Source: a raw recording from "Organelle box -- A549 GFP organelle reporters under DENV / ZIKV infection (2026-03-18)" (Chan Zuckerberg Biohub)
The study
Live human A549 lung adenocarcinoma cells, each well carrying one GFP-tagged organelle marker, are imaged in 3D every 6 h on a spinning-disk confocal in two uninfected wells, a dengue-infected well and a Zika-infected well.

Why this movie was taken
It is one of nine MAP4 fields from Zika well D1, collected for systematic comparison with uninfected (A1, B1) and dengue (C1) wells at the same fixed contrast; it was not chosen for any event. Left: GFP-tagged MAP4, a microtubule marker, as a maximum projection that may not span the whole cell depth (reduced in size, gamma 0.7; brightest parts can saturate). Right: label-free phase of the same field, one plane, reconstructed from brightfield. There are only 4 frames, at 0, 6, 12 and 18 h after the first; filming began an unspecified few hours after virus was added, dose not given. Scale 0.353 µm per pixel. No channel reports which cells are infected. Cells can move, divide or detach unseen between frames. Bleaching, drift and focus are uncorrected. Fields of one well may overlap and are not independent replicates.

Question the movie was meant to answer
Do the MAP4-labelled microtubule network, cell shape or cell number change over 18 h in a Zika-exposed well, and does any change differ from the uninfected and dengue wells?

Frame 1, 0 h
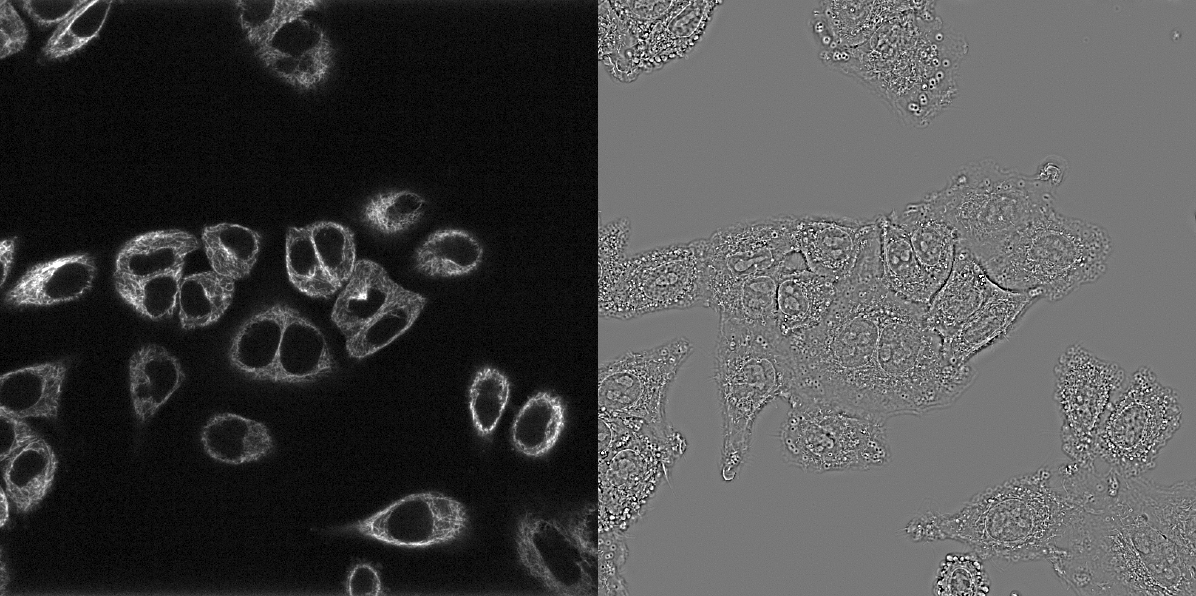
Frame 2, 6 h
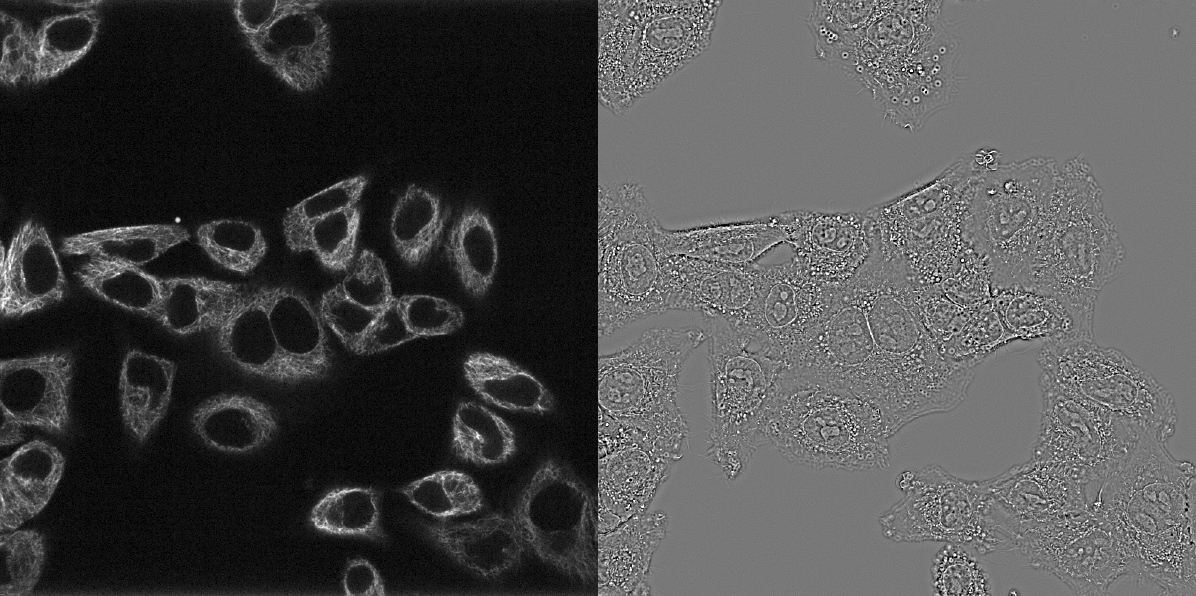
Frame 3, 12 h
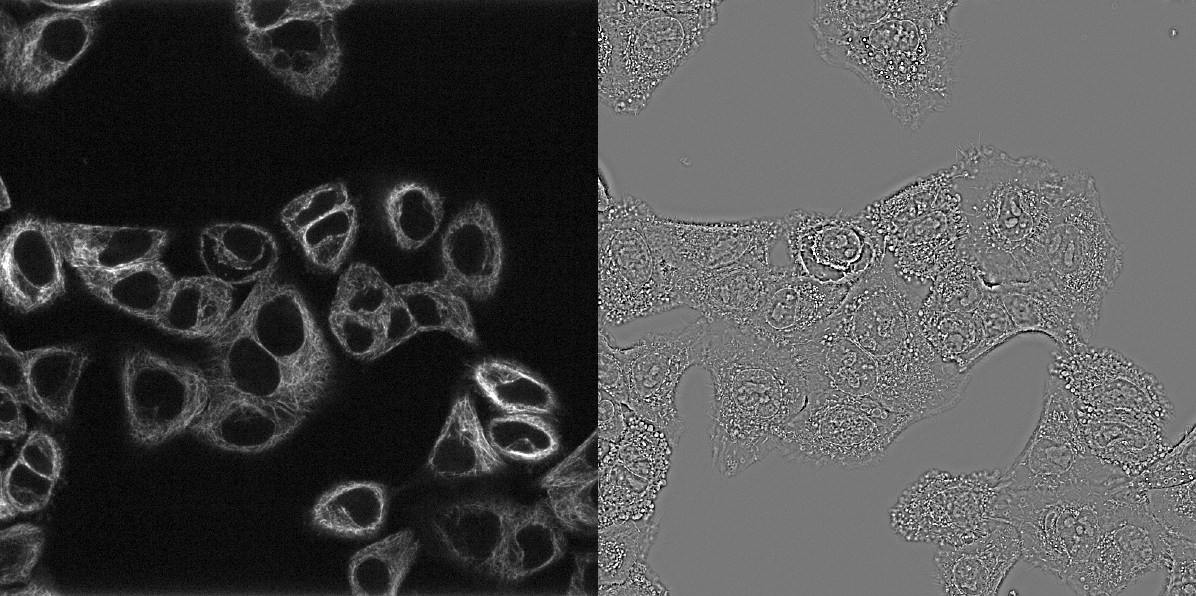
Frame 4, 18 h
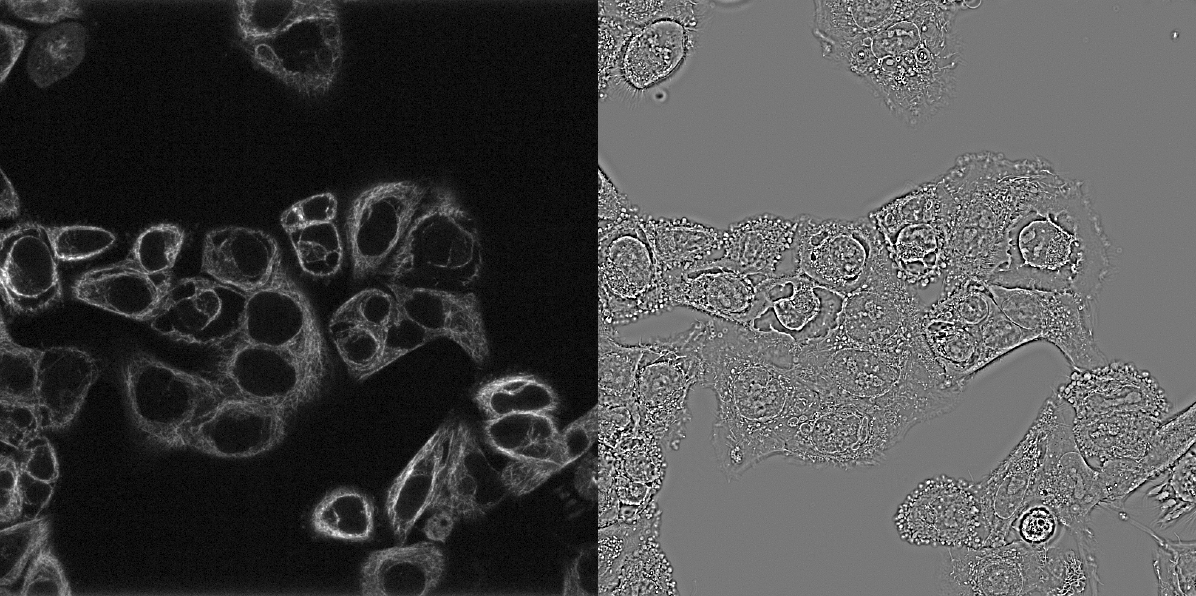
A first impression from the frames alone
MAP4-poor compartments appear around nuclei, in one cell first and then in several. Seen: at 12 h one cell has an inner and an outer MAP4 ring with a nearly empty zone between and a sharp phase boundary. By 18 h several cells have septa, rings or lobed phase boundaries. Known: Zika can swell ER-derived compartments and gather microtubules near the nucleus in other work. Inference: swollen compartments exclude microtubules and leave thin sheets between them. This differs from a simple dense perinuclear cage because the space next to the nucleus is depleted. Macropinosomes, cell-in-cell structures or general stress could also produce it.

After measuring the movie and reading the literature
Zika-well cells hollow out, microtubules squeezed into shells
Late in one Zika-exposed well, lung-cancer cells in three of three fields had large clear compartments that pushed microtubules into thin rims, in the best examples around an island of nucleus and granular material, while none were scored in two uninfected fields and one doubtful cell was scored in a dengue field.

The cause is untested: nothing in these movies reports infection, ER, fluid uptake or depth, and all Zika fields come from one well.

What is seen is real. At 12 h a cell at the top of the island has two concentric MAP4 rings, with a zone between them as dark as the nucleus. A sharp edge in the separate phase image follows the same zone. The cell was ordinary at 0 and 6 h. By 18 h the cell below and the cell at the right edge, both ordinary at 12 h, hold large clear compartments. In these two, nucleus and a granular mass form an island edged by thin MAP4 arcs. The first reading needs one correction: in the first cell the layer touching the nucleus keeps its microtubules, and the empty zone lies outside it.

It repeats. In shuffled tiles at 18 h, 9 of 12 Zika tiles, 0 of 8 uninfected tiles and 1 of 4 dengue tiles held such cells. The dengue cell looks like one cell inside another. Scoring was only partly blind, three Zika calls were weak, and the total number of cells was not counted. Extreme phase contrast rose 1.8 to 2.7-fold in three of three Zika fields from 0 to 18 h; one uninfected field rose slightly, the other and the dengue field fell. Rounded cells add to this. A detector of long phase edges also separated the wells at 18 h but scored as high in early dengue frames, so it is weak support. Lumen smoothness was measured in two ROIs; two others were nearly as rough as cytoplasm.

A maximum projection could make a false dark zone, but not the matching phase edge, so it is an unlikely source of the compartments.

The best explanation, inferred, is the known Zika vacuolization, reported as ER-derived and linked to paraptosis-like death and seen in myoblasts. Macropinocytic vacuoles and a well effect are the main rivals. Zika-infected A549 cells are also known to wrap nucleus and one-sided replication vesicles in a microtubule cage, which resembles these islands. The record has no paper; two key papers could not be opened.

What is left as new is small: vacuoles and microtubule shells seen together in time-lapse, appearing within a 6 h interval in three of three cells followed. In one of one cell followed further, the gap shrank from about 116 to about 17 square micrometres plus slits. Here projection or a change of plane could be the reason, so reversal is only a lead. Z-stacks, denser filming, an ER-lumen marker, dextran and viral staining would decide it.

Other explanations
1. Macropinocytic or endolysosomal vacuoles: could look the same; no fluid-phase or LAMP1 marker, not excluded; about 20%.
2. Well, medium or general stress effect not due to virus: the two uninfected wells argue against a general culture effect, but with one Zika well a well effect cannot be excluded; about 15%.
3. Cell-in-cell: the dengue cell with a crescent second nucleus shows that this mimics the ring. For the three main cells, a single nucleus stays in place and the lumen is lobed, so about 5%; some ZIKV_6 cells may be this.
4. Gaps between cells or retraction: the outer MAP4 rim encloses the gap in the upper cell at 12 h; weaker for the right-edge cell, whose clear zone opens towards a thin lamella; about 5%.
5. Projection, focus or display: MAP4 is a maximum projection that may miss part of the depth, so a dark zone alone could be cytoplasm outside the projected range. A coincident edge in the separate phase image makes this unlikely for existence of the compartments (about 3%). It remains a serious rival for their apparent shrinkage.

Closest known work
Nearest opened, for the vacuoles: PMC6971992 (passages), a review reporting extensive ER-derived vacuoles and paraptosis-like death after Zika, citing Monel 2017. Differs: no microtubule layout in the passages read.
Nearest opened, for the microtubules: PMC13288479 (passages), Zika in A549 cells with asymmetric replication vesicles and nucleus surrounded by a microtubule cage. Same virus and cell line, similar island arrangement. Differs: immunofluorescence; no vacuole passage returned.
PMC7508361 (passages): Zika-infected human myoblasts with strong vacuolization and caspase-independent, paraptosis-like change. Differs: cell type, electron microscopy.
PMC8699624 (passages): toroidal viroplasm with microtubules at its core and around it, SNB19 cells; no vacuole passage.
PMC10754076 (passages): live imaging of Zika replication compartments moving to the nucleus independently of microtubules; no vacuole passage.
Not openable: Monel 2017, PMC5470047; Cortese 2017, PMC5340982. Either may already show part of this.
Left as new: only the live co-occurrence of giant clear compartments with MAP4 shells round a nucleus-plus-mass island, and its timing.

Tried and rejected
MAP4 darkness alone does not separate nucleus from vacuole (both about 0.02-0.05). In the right-edge cell the threshold merges nucleus and lumen (988 um2), so no lumen area is given. The long-edge detector is unspecific: dengue at 0 h (29.7) equals two Zika fields at 18 h. One ROI was misplaced and two lumen ROIs were nearly as rough as cytoplasm. Mean MAP4 over cell area falls from 12 to 18 h in 3 of 3 Zika fields and rises in 2 of 2 uninfected and 1 of 1 dengue, but all Zika fields except the main one are still above their 0 h value, and density and bleaching are uncorrected, so I draw nothing from it. Dengue infection is not verified, so no Zika-versus-dengue claim is made. Searches found no published live microtubule-and-vacuole image for Zika, nor reversible Zika vacuoles; the search covers titles and abstracts only.

